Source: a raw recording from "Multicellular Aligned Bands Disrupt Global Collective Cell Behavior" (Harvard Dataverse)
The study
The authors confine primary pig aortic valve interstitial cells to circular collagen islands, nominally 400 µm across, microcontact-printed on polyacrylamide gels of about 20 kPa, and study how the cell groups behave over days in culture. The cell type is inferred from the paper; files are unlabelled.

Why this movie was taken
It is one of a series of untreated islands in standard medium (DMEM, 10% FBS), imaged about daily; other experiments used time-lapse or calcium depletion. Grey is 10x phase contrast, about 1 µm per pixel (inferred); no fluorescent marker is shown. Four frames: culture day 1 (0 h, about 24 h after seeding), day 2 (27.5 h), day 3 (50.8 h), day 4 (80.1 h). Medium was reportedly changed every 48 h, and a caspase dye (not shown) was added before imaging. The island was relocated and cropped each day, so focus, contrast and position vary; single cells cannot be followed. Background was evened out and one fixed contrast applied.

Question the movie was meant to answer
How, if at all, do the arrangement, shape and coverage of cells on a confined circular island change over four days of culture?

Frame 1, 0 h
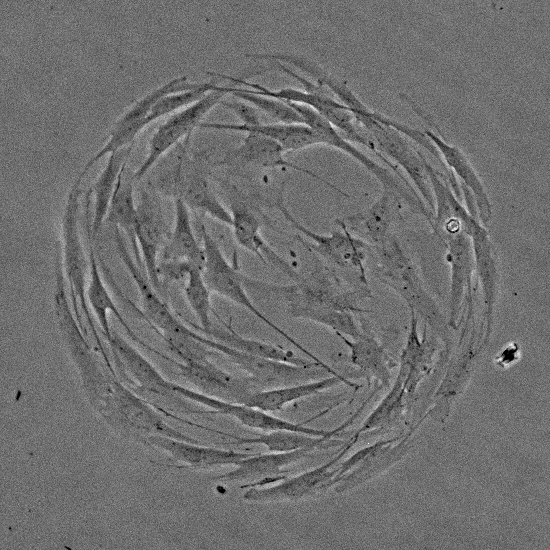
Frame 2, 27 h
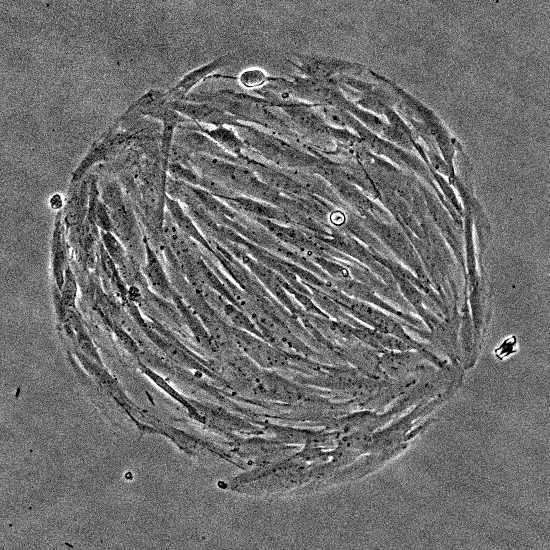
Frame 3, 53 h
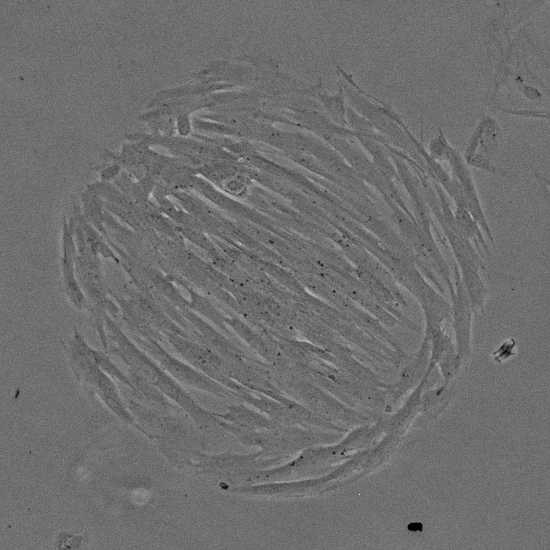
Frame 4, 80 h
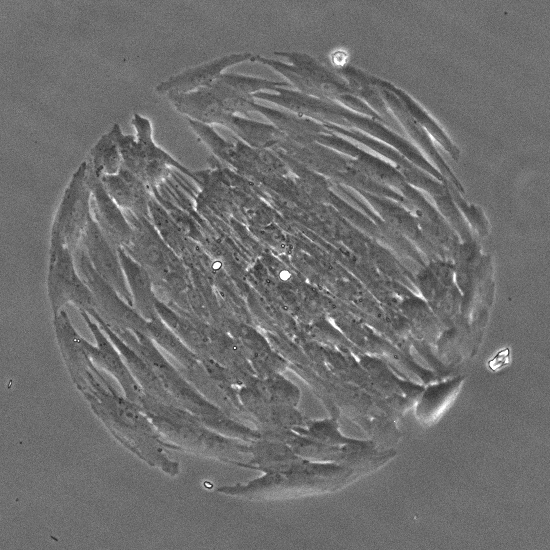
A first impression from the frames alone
A dense, granular central band links the two failed ends and may be a second cell layer or a condensed contractile cord. Frames: at 80 h the central cells look dark, granular and finely ridged. The mass has abrupt, ledge-like margins, next to the notch floor and toward the lower right, while the cells on both flanks stay smooth and separate. The band runs along the axis between the two damaged ends. Inference: cells may have piled up or overlapped along the axis, so that the band shortens and pulls its ends off the rim, or the pile may be material that recoiled after the tears. Deposited matrix, or vesicles from stressed cells, could look the same. The earlier notes call it perhaps thicker but do not connect it to both breaches.

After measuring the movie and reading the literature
Granular island centre near a torn rim
By day four the middle of this one patch of heart-valve cells looks grainier and less orderly than its sides and a notch has opened near one end of the cells' common direction, but whether the middle is thicker, layered, or pulled the rim loose cannot be told from these pictures.

What the finding needs most could not be tested or went against it. A second layer needs height, and these are single-plane phase images. A cord that pulls the rim loose needs time order and traction, and frames are about a day apart. A band that links two failed ends needs dense material reaching both, and the fine texture instead fades toward both ends, forming a nearly round central patch (aspect 1.14). Rim loss on this island shows no axial excess once measured (0.03): the notch is near one pole, a bottom gap is far off the axis and was already under way on day 2, and the lower-right end may be a raised fold rather than missing rim.

What is seen is narrower. At 80 h the centre is grainy and finely ridged while the sides are smoother with open gaps. In that same frame the core has more dark spots than the flanks (176 versus 141 per 10,000 px) and lower local order (0.49 versus 0.71). Beside the notch one abrupt ledge faces strips and strands about 40 px long, which looks like a sheet drawn back from an opening; that is inference.

Across the last frames of four islands, spots are more frequent and order lower in the core in 4 of 4, but spots stand out along the true axis in only 1 of 4, and one island reverses the darkness difference. Thus a grainy centre is common here and is not specifically a band. Hand-placed breaches favour the axis (7 of 9 within 25 degrees), but they were placed by eye with some off-axis losses left out, and the measured test worked in only 2 of 4 last frames, with no axial excess in one and a modest lean in the other.

Layering stays open. Crossed ridges are relatively stronger in the core than in the flank of frame 4 (0.48 versus 0.33), about what adding a crossed copy at 25-35% strength to the flank produces. But the core read 0.47 on day 2, before the ledge, and granules would raise the value too. A full crossed layer is unlikely; a weak or parallel one is not excluded.

I favour crowded, aligned cells under tension with local recoil at the notch, at about even odds. The source paper could not be opened; its record names aligned bands and traction with banding, and my memory that it reports detachment at band ends is unverified. The nearest paper opened, on myoblast sheets, describes perpendicular bilayers at stationary defects. Nothing new is established. A z-stack of nuclei across the ledge would decide whether it is a step.

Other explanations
1. Local overlap or second layer, about 25%. For: one abrupt ledge, grain, lower coherence, and within frame 4 the ratio of perpendicular to parallel ridge energy is higher in the core (0.48) than in the flank (0.33; tile medians 0.47 and 0.31). Adding a crossed copy at 25-35% strength to the flank gives 0.44-0.50, so a weak crossed component of that size would look like the core. Against: the day-2 core already reads 0.47 and day-3 0.43; only 1 of 35 core tiles exceeds 0.7, the same count as 1 of 34 in the flank; isotropic granules would raise the ratio too. A full crossed layer (0.99) is unlikely; a weak or a parallel one is not excluded.
2. Vesicles or granules in crowded or dying cells, about 15% as sole cause. For: dark spots and bright round bodies in the centre. The caspase channel is not shown.
3. Focus, contrast or processing, about 10% as sole cause. Cannot easily make the ledge or a same-frame core/flank difference, though a height or focus gradient across the island could add to it.
4. Deposited matrix: untestable here.

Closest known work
Nearest paper opened: PMC10019763 (passages). Aligned C2C12 sheets form bilayers at stationary +1/2 defects, with perpendicular layers. Same: piling in an aligned sheet. Differs: cell type, no confined island tearing, and a perpendicular layer is not established here. Left as new: nothing established; only the untested idea of layering at the ledge of a torn valve-cell island.
PMC8478414 (opened, passages): confined rat embryonic fibroblasts retract and aggregate centrally on soft substrates; boundary alignment there is radial.
PMC11285874 (opened, passages): cells detach at an adhesive boundary and move up and rearward; starts from 3D aggregates.
PMC10334361 (not openable; record only): same system, aligned bands.

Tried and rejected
Automated outer-edge profile: missed the visible notch, not counted. Rim coverage from a fitted circle: found the notch, used for main; not used for 12-1 and 18-2 day 4, where segmentation or the circle fit failed. Uncorrected texture and darkness profiles: noisy. Hand-placed breaches: kept only as unblinded description. My first reading that the crossed-ridge test shows no crossed population was too strong, since it compared the core with day 2 and left out the same-frame flank; withdrawn. Likewise the claim that both poles failed in all islands: withdrawn.

Could processing have made it? Each frame was divided by its smoothed background, given one fixed contrast and stored as 8 bits. That can weaken or shift broad darkness and clip bright bodies, so the darkness difference is the least secure result. There is no projection or averaging in the described processing; it is a single plane, so overlap, height and defocus are mixed. Daily sampling hides the order of events.

